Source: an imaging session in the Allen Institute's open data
# Inhibition changes hands as the visual cortex dozes

Twenty minutes into an hour of watching moving stripes, this mouse all but stopped running. Soon afterwards its visual cortex began to pulse, once or twice a second, in slow waves like those of drowsiness or light sleep. The waves came and went for the rest of the session and filled about 21 minutes in all.

The inhibitory neurons did not simply quieten. More than half of them faded, but one in five became more active. One large, deep cell that had been almost silent switched on with the waves. Meanwhile the stripes kept moving, and the cortex kept registering them. By the end, sustained visual responses during waves were about a third of their alert size, yet the inhibitory population signalled the direction of a clear stimulus about as accurately as before.

## The cells and the experiment

Cortical inhibitory neurons come in several families. Parvalbumin cells restrain the cell bodies of excitatory neurons, and somatostatin cells restrain their dendrites. VIP cells mostly inhibit other inhibitory cells. Near the surface, neurogliaform cells and their relatives act on the dendritic tufts that receive feedback from other areas. Which family is active therefore shapes which inputs the cortex can use.

In this seven-month-old female from the Allen Institute, inhibitory neurons of all families were targeted with the calcium indicator jGCaMP8s. Two fields of primary visual cortex, each 400 µm wide and one above the other, were imaged together about 43 times a second. The upper field, 83 µm deep and near the border of layers 1 and 2, held 77 cells. The deep field, at 371 µm and probably around layer 4, held 68. The family of each cell is unknown. Activity is given as the percentage change in a cell's fluorescence from its baseline, and differences are given in percentage points.

The mouse was head-fixed on a wheel and had no task. It saw 1,096 drifting gratings in eight directions, each lasting two seconds and followed by one second of grey. One series varied contrast from 5% to 80%. The other varied speed from 1 to 15 cycles per second (Hz). Both ran twice, with six minutes of grey screen in the middle of the session.

## Slow waves take over a third of the hour

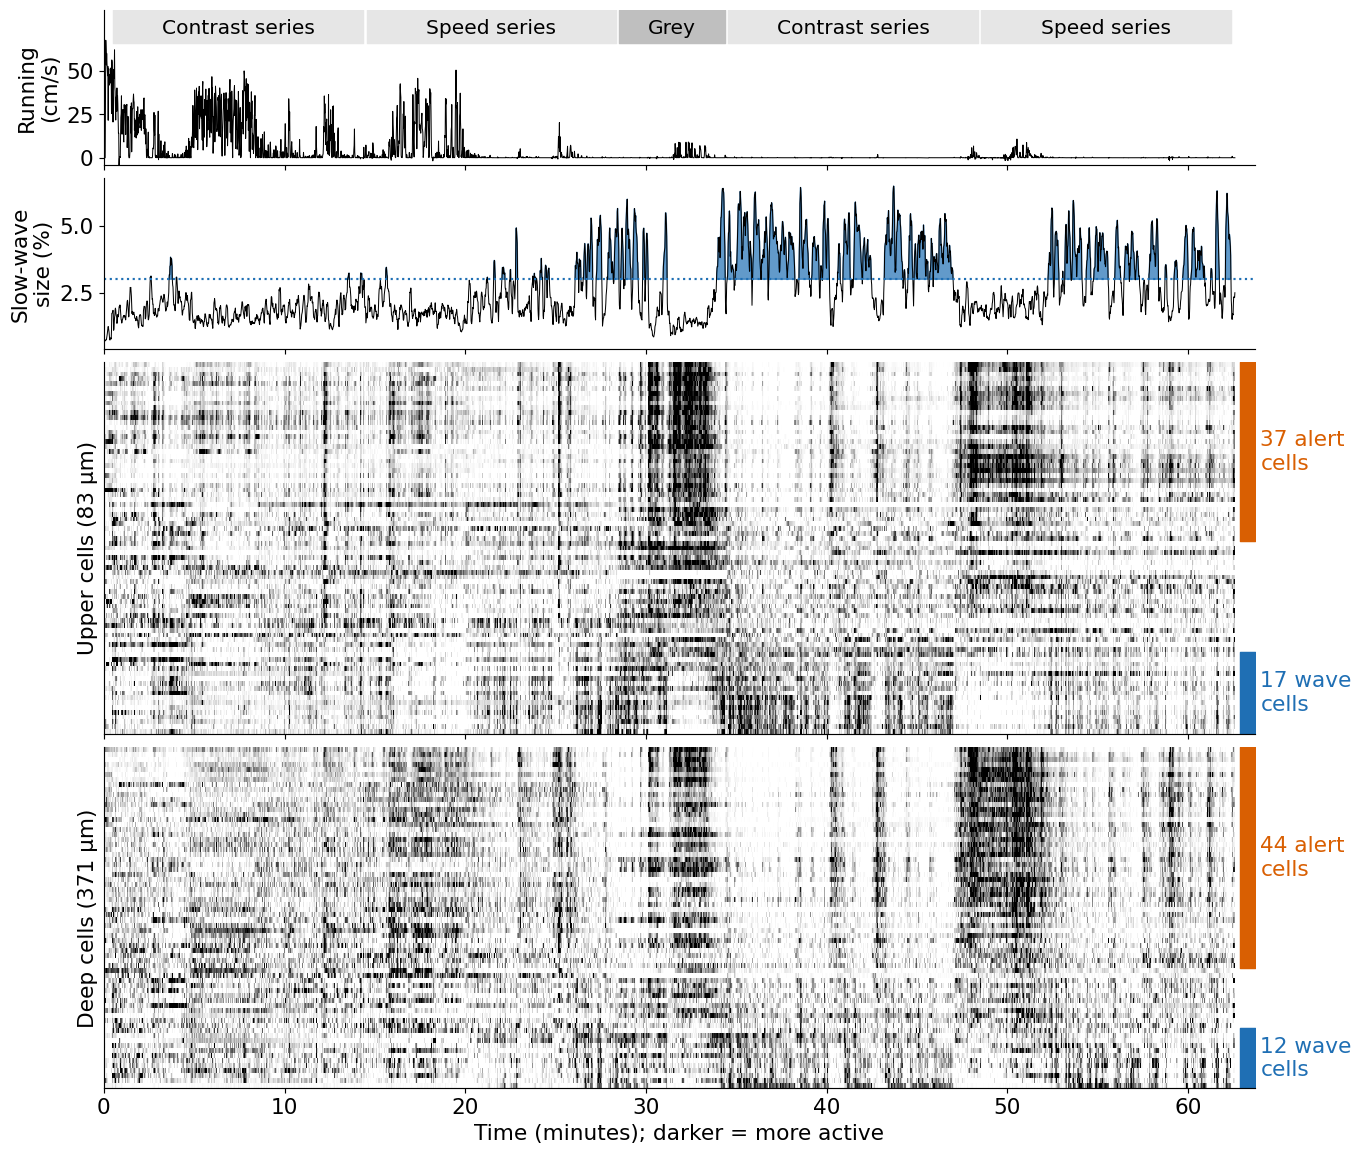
The mouse ran for 53% of the first 20 minutes and 3% of the remainder. Slow waves did the reverse, occupying 3% and then 48%. They were clearest in the neuropil, the mesh of labelled axons and dendrites between cell bodies. Here "slow waves" means that the deep neuropil fluctuated by more than 3% at 1–4 Hz, a size it almost never reached during running. "Alert" means that it fluctuated by less than 2.3%, whether or not the mouse moved.

On the grey screen the rhythm peaked just under 2 Hz, so it did not need the gratings. Episodes longer than five seconds occurred 63 times, with a median length of 18 seconds and the longest over a minute. The neuropil at the two depths rose and fell almost as one (correlation 0.96), as its smaller fluctuations also did during running. Individual cells were drawn in too: at the wave frequencies, the average correlation between an upper and a deep cell rose from 0.05 during running to 0.20, or from 0.02 to 0.06 with all neuropil light removed.

Shaking of the brain is an unlikely cause. The waves were largest when the wheel was still, and cells brightened together, whereas a shifting focus should brighten some and dim others. The probable cause is the familiar alternation of cortex between firing and silence when arousal falls. Head-fixed mice often fall asleep during imaging (Turner and colleagues, eLife, 2020). Without brain-wave, muscle or pupil measurements, however, sleep and drowsiness cannot be told apart here.

## Two groups of inhibitory cells trade places

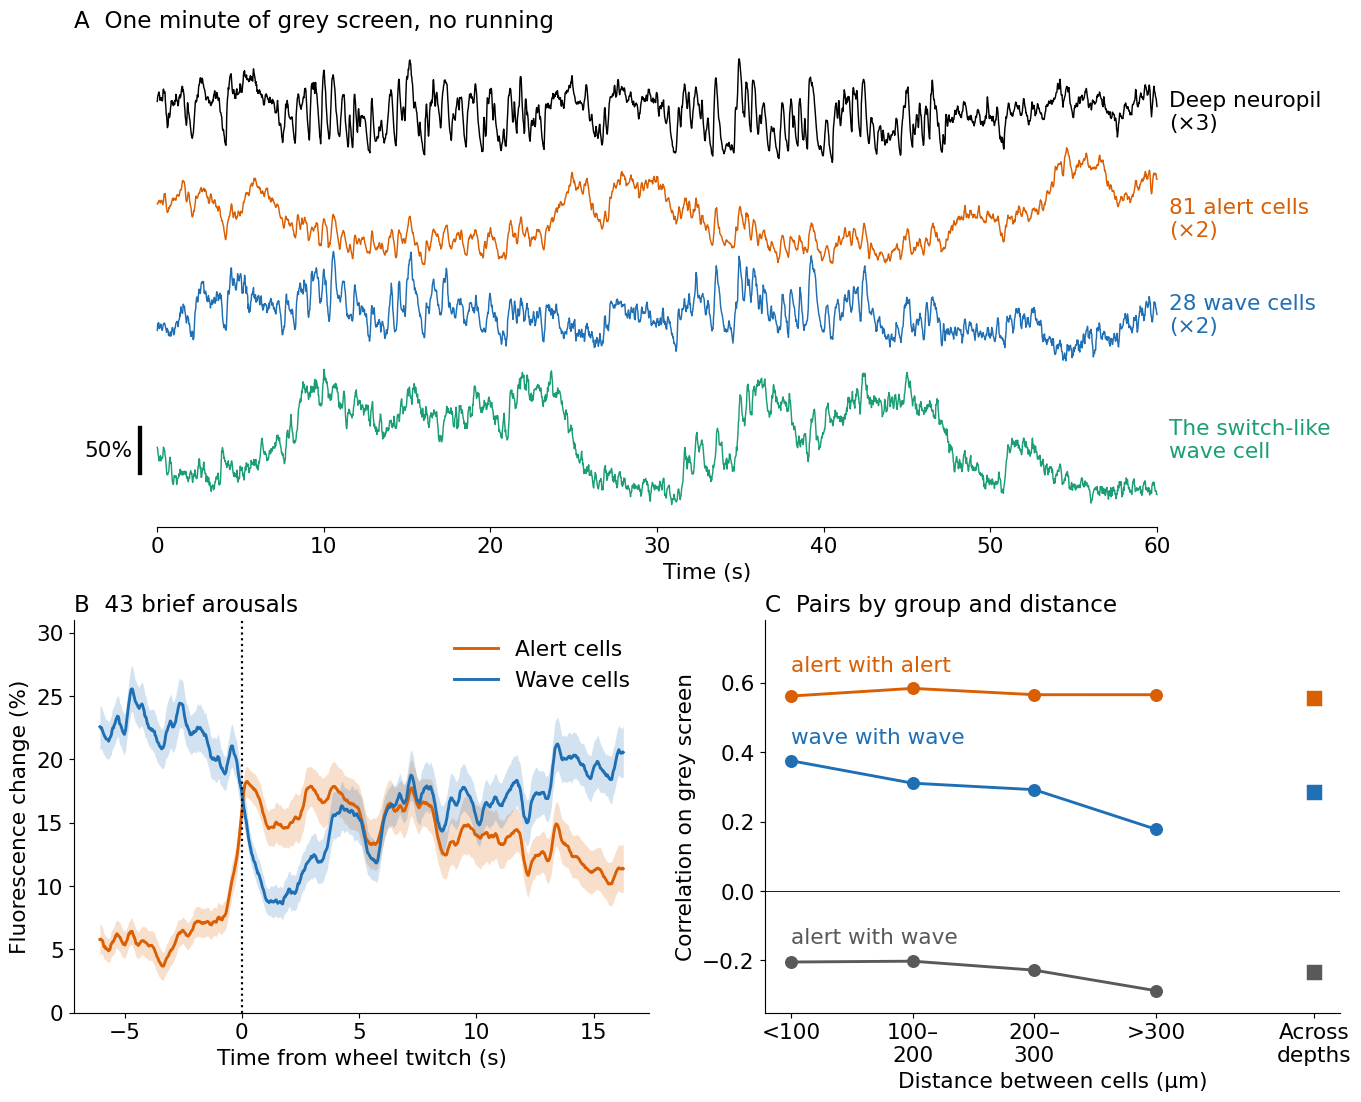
Of the 145 cells, 81 (56%) became reliably less active as the waves grew. These "alert cells" fell from an average of 37% in the alert stretches after minute 20 to 7% during waves. They were most active in those late arousals, having averaged only about 20% in the first 20 minutes. Another 29 (20%), the "wave cells", rose from 7% to 21%. The remaining 35 had no reliable preference, and the groups are best seen as two ends of a range. Wave cells occurred at both depths, 17 above and 12 below, although only three of the deep ones brightened outright rather than relative to a dimming neuropil.

A cell's preference was a stable trait. Preferences on the grey screen matched those during gratings (correlation across cells 0.85), and they were almost unchanged when only motionless periods were counted (0.97). The exchange reversed with each return to alertness, which slow drift of the image cannot explain.

Arousal acted quickly. On 43 occasions a twitch of the wheel, typically under a centimetre, interrupted a spell of waves (panel B). Alert cells climbed from 5% to 15% and were halfway there 0.4 seconds before the wheel moved. Wave cells dropped from 23% to 10% within about a second. The return was slower, taking roughly ten seconds after a lone twitch. The average in the figure recovers later because about half the twitches were followed by further movement.

The two groups were opposed only over seconds. Within a single wave they rose together, although wave cells followed the rhythm more closely (correlation about 0.6, against about 0.4). This suggests two separate influences: a shared pulse of excitation on each wave, and a slower signal that sets how readily each cell answers it.

Acetylcholine is a good candidate for the slower signal. Bugeon and colleagues (Nature, 2022) found that inhibitory subtypes favouring active states express more excitatory acetylcholine receptors, while those favouring synchronised states express more inhibitory ones. The latter included parvalbumin basket cells and one neurogliaform-like subtype, which are reasonable guesses for the deep and upper wave cells respectively.

Movement largely fitted the same scale. Cells that rose when the mouse walked on the grey screen tended to fade during waves, both above and below (correlations about −0.6 and −0.5). For the early, faster running during gratings, that relation held in the upper field (−0.49) but vanished in the deep one (0.09). How a deep cell responds to movement may therefore depend on the stimulus or the pace.

## One deep cell behaves like a switch

The most strongly state-dependent cell lay in the deep field (green trace in panel A). It exceeded 30% activity for only 0.4% of the first 20 minutes, and it stayed quiet during the pauses between runs. During slow waves it exceeded that level 80% of the time, holding plateaus near 80% fluorescence change for many seconds. In alert periods over the whole hour it did so 2% of the time. A twitch of the wheel cut its activity by two thirds, whereas strong gratings did not switch it off.

The signal was the cell's own. During waves its cell body brightened by 18% in raw fluorescence while the surrounding neuropil dimmed by 2%, and no upper cell lay directly above it. It was also large, about 19 µm across against a median of 15 µm in its field.

This behaviour resembles that of a rare somatostatin type marked by the gene Chodl. Those cells make up less than 1% of cortical inhibitory neurons and send axons for millimetres. They are active in low arousal and mostly silent in high arousal, and stimulating them synchronises the cortex (Ratliff and colleagues, Nature, 2026). One cell in 145 would fit that rarity, but the identification is a guess. Nothing here shows that this cell started the waves. Its calcium signal followed their size by about a second, a delay to which the indicator itself contributes.

## State matters more than position

On the grey screen, a single pattern accounted for 42% of the second-to-second variation in the population. That pattern was essentially the exchange between alert and wave cells, and it tracked wave size closely (correlation of magnitude 0.84).

Alert cells, identified from the grating periods alone, moved together on the grey screen however far apart they were (panel C). Their correlation was 0.56 within 100 µm, 0.57 beyond 300 µm, and 0.56 between the two depths. Alert and wave cells were opposed, averaging −0.23 both within and between depths. The groups were intermingled, and neighbours were no more alike in state preference than distant cells. Only pairs of wave cells hinted at local structure, falling from 0.38 to 0.18 with distance, and that evidence is modest.

Pairs that fluctuated together on grey also fluctuated together across repeats of a grating (correlation across pairs 0.82 above and 0.77 below). Shared changes of state probably supply much of this match, which was only 0.48 and 0.23 for gratings in the first 20 minutes. Grey-screen partnerships said little about which directions two cells preferred (0.14 and 0.11). Spontaneous activity in these cells thus mainly reflects the animal's state. A widely broadcast signal, read differently by each cell type, would produce this arrangement.

## Strong gratings turn down most upper cells

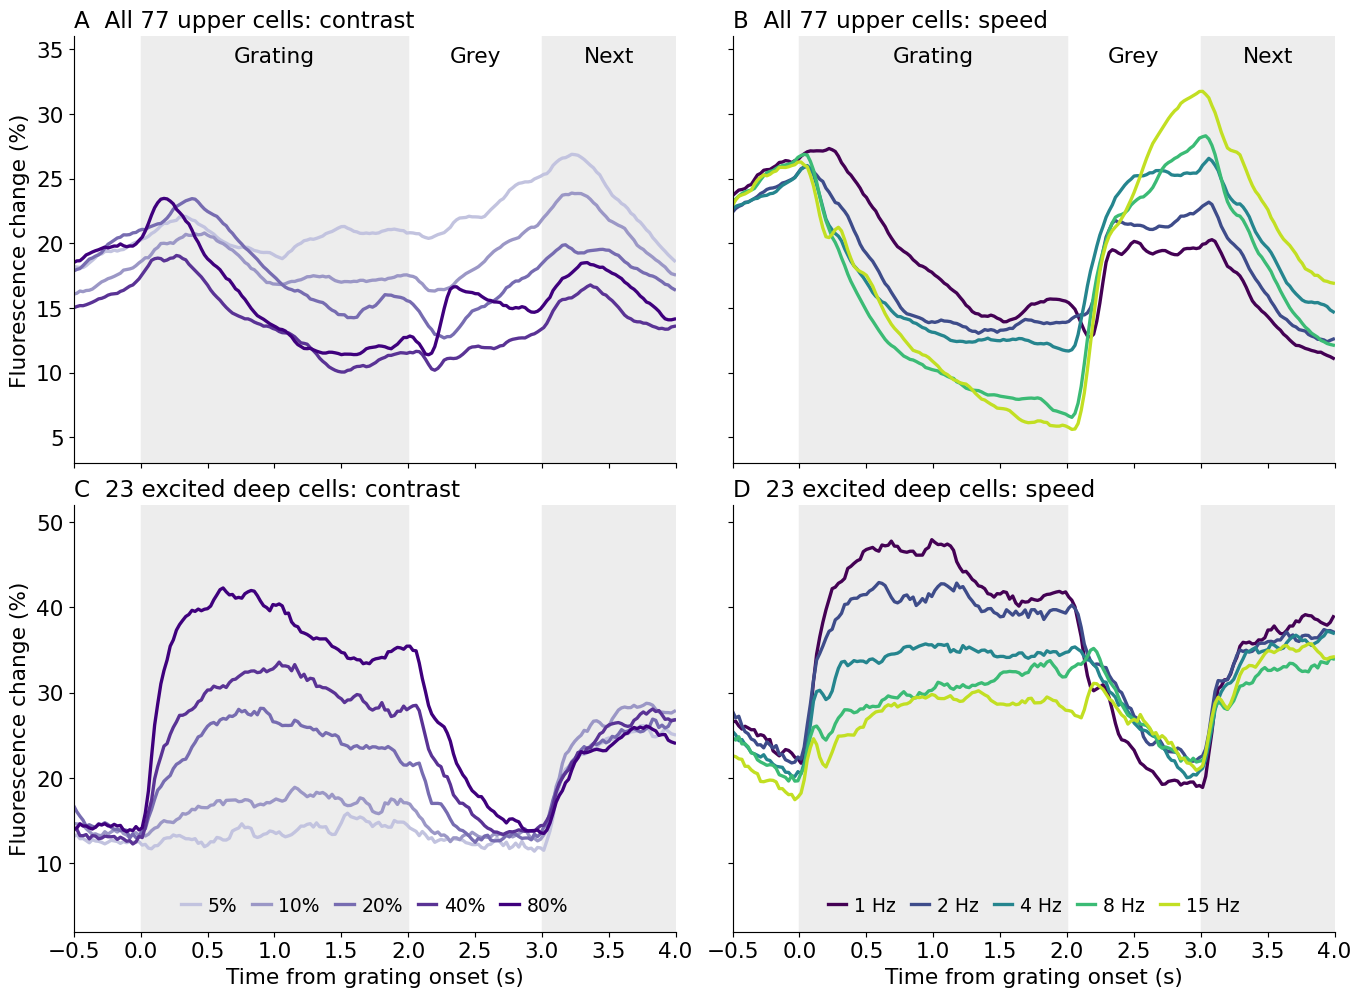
In the alert mouse, full-strength gratings (80% contrast, all speeds together) suppressed 69 of the 77 upper cells and excited only five. The deep field was divided, with 34 cells suppressed and 23 excited. The excited deep cells reached half their sustained response in roughly 80 milliseconds. The upper cells sank more gradually, taking about half a second to get halfway, although calcium signals always fall more slowly than they rise.

The suppression was more than the fading of a burst from the preceding grey interval. On 13 occasions outside the slow waves a grating was skipped, and nearly every time the upper cells kept climbing, on average from 19% to 31%. Nor did it require movement: 71 upper cells were suppressed when the mouse was alert and still, and 54 when it ran.

Contrast pushed the two populations in opposite directions. Late in a grating, upper cells stood at 21% for the faintest contrast and 12% for the strongest. Over the same range, the response of the excited deep cells grew from under 2 points to 23. This resembles the opposed contrast tuning of VIP and somatostatin cells, which inhibit one another (Millman and colleagues, eLife, 2020). Upper alert cells may include VIP cells, neurogliaform relatives, or members of the Sncg family, which Bugeon and colleagues found to be uniformly suppressed by gratings. The few faint trials did not reveal the preference for one direction reported for VIP cells.

Speed broke the mirror image. From 1 to 15 Hz the average response of the excited deep cells halved, from 20 points to 10. Yet the upper cells sank further, from 15% to 6%. Fifty-three upper cells fell reliably with speed, and none rose. About six of the excited deep cells bucked their group's trend and preferred fast gratings, so they or unrecorded cells could supply extra inhibition. Alternatively, fast gratings may withdraw excitation from the upper layers. The upper neuropil also dimmed most at high speeds, which fits a general loss of drive.

## Upper cells carry the last grating into the next

The order of the curves in panel B flips when the grating ends. The fastest gratings suppressed upper cells most, yet left them most active afterwards. Late in the grey interval they stood at 30% after a 15 Hz grating and 19% after a 1 Hz grating, and 57 of the 77 cells showed this trend reliably. Contrast left the opposite trace (panel A). Cells stood at 15% after the strongest slow grating and 24% after the faintest. Deep cells outside the excited group showed both effects too.

These differences outlasted the interval. At the end of the next grating, about three seconds after the first had vanished, upper cells were still about 5 points lower if the first had been strong rather than faint. They were about 4 points higher if it had been fast rather than slow. Each estimate is uncertain by a little over one point. By then the excited deep cells showed no trace of contrast, though a similar trace of speed could not be excluded.

A simple rebound from inhibition explains this poorly. Deeper suppression by contrast produced less activity afterwards, and the cells most suppressed by speed were not those that recovered most. One possibility is that slow, strong gratings leave a lingering inhibition, whereas fast ones withdraw drive that returns as soon as they stop. In either case, inhibitory activity near the cortical surface depends on the last few seconds of vision as well as on the present image.

## The dozing cortex still registers direction

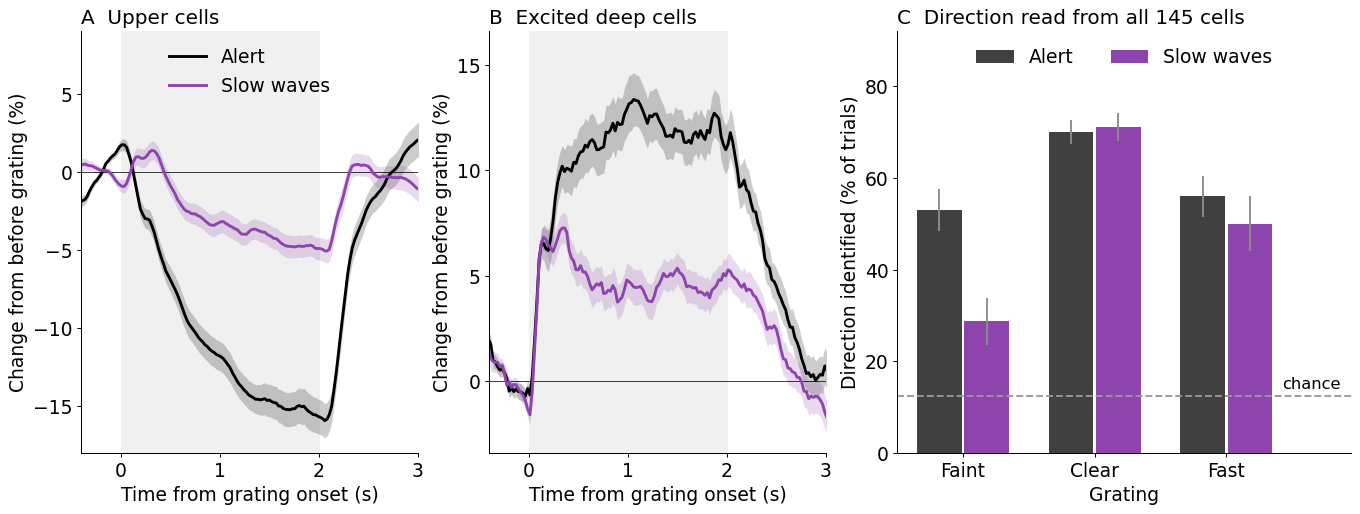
The final series mixed 97 alert trials with 119 slow-wave trials, which allows a comparison at a similar time and with little running. During waves, the suppression of upper cells shrank from 13 points to 4 (only to 9 in the earlier speed series), partly because they had less activity to lose. The sustained response of the excited deep cells shrank from 12 points to 5. Their first 200 milliseconds measured about 6 points in both states (panel B), but during waves this included a burst in the surrounding neuropil. With that light fully removed, the early response lost a little over a third and the sustained response nearly two thirds. Visual input therefore still arrives, and the waves may chiefly weaken the amplification that normally follows.

Information about direction survived. In the alert mouse, 52 deep and 32 upper cells distinguished between directions. For clear gratings (at least 20% contrast, up to 4 Hz), the population's activity identified which of eight directions was shown on 70% of alert trials and 71% of slow-wave trials. These were trials not used to learn the patterns, and chance is 12.5%. Accuracy was 81% during running and 63% in alert stillness. The neuropil also carried direction, but removing all its light left the cells' accuracy intact. The eyes were evidently open enough to see.

Accuracy held because the part of the response that distinguishes directions shrank far less than the average response, by 16% above and 28% below. Trial-to-trial scatter shrank by a similar amount, 16% and 22%. The pattern was not identical in the two states, however. With matched trials, a readout learned in one state scored 59–67% in that state and 43–48% in the other.

Faint gratings, of 5–10% contrast, fared worse, falling from 53% correct to 29%. It is tempting to link this to the fading of the alert cells, since VIP cells are thought to amplify weak stimuli. But most alert trials with faint gratings came early, often during running. The 17 that came late scored only 35%, so the loss cannot be assigned to slow waves alone.

## What this session can and cannot show

These results come from one hour in one mouse, and they say nothing about learning. Excitatory neurons were not recorded, so the consequences of the exchange for cortical output are unmeasured. The deep field dimmed by about a quarter over the hour, and its cells are harder to separate from the neuropil. Its counts of wave cells and excited cells depend on removing that background, whereas the upper counts barely change. The logged stimulus times ran 20 seconds early and were realigned to the cells' responses, so latencies are approximate. The order of contrasts and speeds was also inferred from those responses.

Within those limits, the session shows that a motionless mouse can have two very different patterns of inhibitory activity, and that arousal begins to exchange them within about a second. The change determines which inhibitory cells are active and how strongly they answer a sustained stimulus. It leaves the population's report of a clear moving pattern largely intact.

